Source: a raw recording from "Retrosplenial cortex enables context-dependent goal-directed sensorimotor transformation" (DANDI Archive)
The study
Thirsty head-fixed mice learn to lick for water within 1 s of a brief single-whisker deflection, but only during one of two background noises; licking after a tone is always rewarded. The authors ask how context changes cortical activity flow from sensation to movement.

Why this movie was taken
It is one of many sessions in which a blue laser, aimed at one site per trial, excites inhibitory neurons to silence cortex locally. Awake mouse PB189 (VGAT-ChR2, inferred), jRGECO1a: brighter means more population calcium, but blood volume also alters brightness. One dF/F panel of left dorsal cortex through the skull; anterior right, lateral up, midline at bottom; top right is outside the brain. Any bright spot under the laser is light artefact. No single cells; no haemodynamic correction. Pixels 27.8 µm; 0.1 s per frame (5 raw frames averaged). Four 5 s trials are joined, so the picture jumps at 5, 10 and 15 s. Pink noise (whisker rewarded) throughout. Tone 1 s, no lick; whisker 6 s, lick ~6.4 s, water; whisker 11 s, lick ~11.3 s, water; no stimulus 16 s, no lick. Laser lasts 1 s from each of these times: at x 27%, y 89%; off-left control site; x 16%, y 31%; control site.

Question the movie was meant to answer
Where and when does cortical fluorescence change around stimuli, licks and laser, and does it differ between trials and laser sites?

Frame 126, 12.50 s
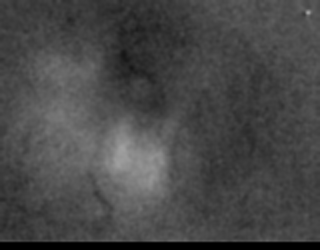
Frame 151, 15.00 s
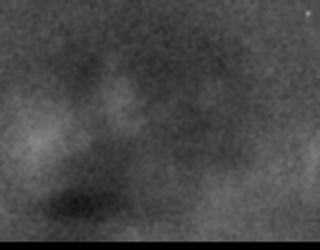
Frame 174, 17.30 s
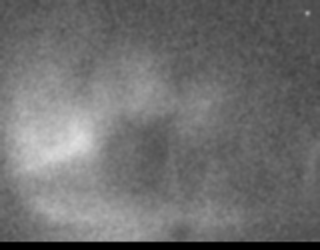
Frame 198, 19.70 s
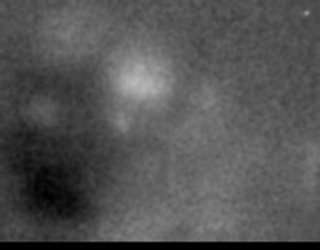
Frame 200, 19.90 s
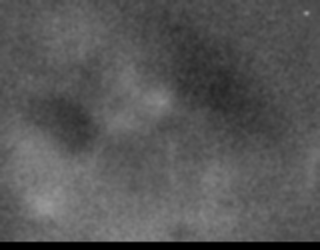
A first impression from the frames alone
A compact medial territory stays out of unstimulated activity that surrounds it, yet is the patch that lights up after licking. Seen: at 17.3, 17.6 and 18.1 s active visual, somatosensory and midline cortex surround a compact dim territory; similar gaps appear at 2.2, 4.5-4.7 and 17.0 s. Roughly the same territory is the bright patch at 7.3 and 12.5 s, and again at 9.3-9.6 s with no lick or laser end listed. It is among the deeply dim areas at 13.6 s, about a second after its activity. Inference: this looks like a functional module with its own drive, perhaps body or posture input, that uncouples from visual-retrosplenial activity during stillness. Its return at 9.3-9.6 s weakens laser offset as the only cause of the post-lick patch and favours body movement or later licks.

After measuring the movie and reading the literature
Mouse limb and trunk patch sometimes acts alone
In two mice, a patch of cortex at about the place for hindlimb and trunk touch sometimes flares alone and sometimes stays a little dimmer than its active neighbours, as an ordinary body-sensing area might when the body moves or keeps still, although body movement was not measured.

What is missing comes first: no body video, no touch map. Whether the animal was still, what drives the patch, and which area it is are therefore inferred.

Mouse cortex has a body map. Medial to the whisker field lie limb and trunk areas, with parietal cortex behind. The first reader saw a patch there that stays dark while its neighbours light up, yet shines after licking.

Both sights are in the pixels. From 17.2 to 18.1 s the patch reads 0.5-1.3% while its surround reads 1.1-2.1%, and the gap survives six choices of zero. At 7.3, 9.4 and 12.3 s the patch exceeds its surround by 1.4-3.5%. The average bright patch lies inside the larger average dim one, with modest overlap (IoU 0.43). But "stays out" is too strong. In the main gap the patch is above its own baseline, and at 18.6 s in the same trial it jumps to 4%. The 2.2 s gap follows direct laser silencing; the 4.5-4.7 s gap depends on the choice of zero. In no-lick frames the patch follows its surround in 5 of 5 calcium movies, only slightly less than other sites do in 4 of 5. Gaps are unusually common only in this movie, though seen by eye in three others.

A local unit is supported. A seed there gives a compact patch in 5 of 5 calcium movies from two mice, sharper than 88-99% of other sites, and ordinary in the one tdTomato mouse. The likeness of its maps between movies is no better than for other sites once distance is removed.

After the laser, the patch exceeds its surround by more than 1.2% in 7 of 8 lick trials; in no-lick trials it exceeds it at all in 4 of 8. The difference holds in PB189 but not in PB187, and not later in trials. Laser rebound may therefore contribute. It cannot explain everything: the largest solitary burst, in 16214121, has neither laser nor listed lick response. Body movement, with or without licking, is the simplest account.

In the passages read, the source paper tracks the face and lists no limb/trunk seed or result. The nearest known paper, PMC8285666, reports movement-linked limb/trunk activity in a whisker-lick task; PMC13537763 shows trunk S1 and area A carrying posture signals. What remains is a single-trial view of an ordinary body-sensing area, and a weak, untested hint of selective quietness. Aligning all sessions to body movement, licks and laser ends would decide.

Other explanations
1. Laser-offset rebound: about 25% as main cause of the post-lick patch. For: T peaks 0.5-0.6 s after laser end in two no-lick trials of 16214071 (off-cortex laser); the lick effect is not significant in PB187 and is absent later in trials; the 2.2 s gap follows direct silencing. Against: the 9.45 s burst with no laser; bursts before or during laser in 16214131 and 16214058; other no-lick laser ends give -0.7 to +0.6.
2. Haemodynamics: about 5% for bright events, 25% for slow troughs such as 13.6 s. In the one tdTomato mouse T-ring SD is 0.05-0.09 against 0.50-1.06 in calcium movies, with no T peaks. For: vessel-shaped dark lines at 12.5 s.
3. Processing. Each pixel's 25th percentile, pooled over four joined trials, sets its zero: enough to make the 4.5-4.7 s gap doubtful, not the 17.2-18.1 s gap, which survives six zeros. Averaging 5 raw frames blurs timing but cannot make a local gap. Choice of excerpt may explain why gaps are commonest in this movie. Removing the whole-cortex mean can sharpen any seed map, hence the 177-site control.
4. Area A rather than trunk S1: about 25%, not separable here.
5. A special uncoupling in stillness: about 10%; coupling and gap frequency are not consistently extreme.

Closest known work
Nearest: PMC8285666 (opened by word search), widefield calcium in mice doing whisker-to-lick: activity rises in PPC and limb/trunk areas before licking in hit trials and becomes localised to ALM in trials without jaw movement. Same: limb/trunk activity tied to movement in such a task. Differs: before, not after, licks; averages; no dim gap in the passages read. What is left as new: only the single-trial view, a limb/trunk patch that flares alone and at other times lags its active neighbours.
PMC13537763 (opened): trunk S1 at the back of S1 with area A behind it; neurons in both relate to paws, tail and body-holder angle; A shares fluctuations mainly with trunk S1. Differs: single cells, no gap.
PMC10120783 (opened by word search): S1 nodes most active in steady walking; most areas decorrelate in locomotion. Differs: decorrelation in movement, not stillness.
PMC7179949 (opened by word search): local components; S1 among the best signals for paw position. Differs: no gap.

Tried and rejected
Laser end as the cause of every bright event: rejected by 16214121. Blood as sole cause: no T peaks in tdTomato, one mouse. A gap special to T in every movie: not found (rank 0.61-0.99). Map similarity between movies as proof of a module: ordinary once distance is removed (rank 0.63). Lick effect in each mouse separately: PB189 p=0.036, PB187 p=0.39; late window p=0.65. Single-frame outlines of dim gaps failed at 2.2, 4.5-4.7 and 17.0 s, where they leaked into dim frontal or lateral cortex, so averaged maps were used. Negative correlation of T with visual cortex after removing the whole-cortex mean was not used, because that step produces negatives. Skewness was not consistent. Gaps were no clearly commoner in no-lick than lick trials (22% v 11% of post-laser frames; untested).

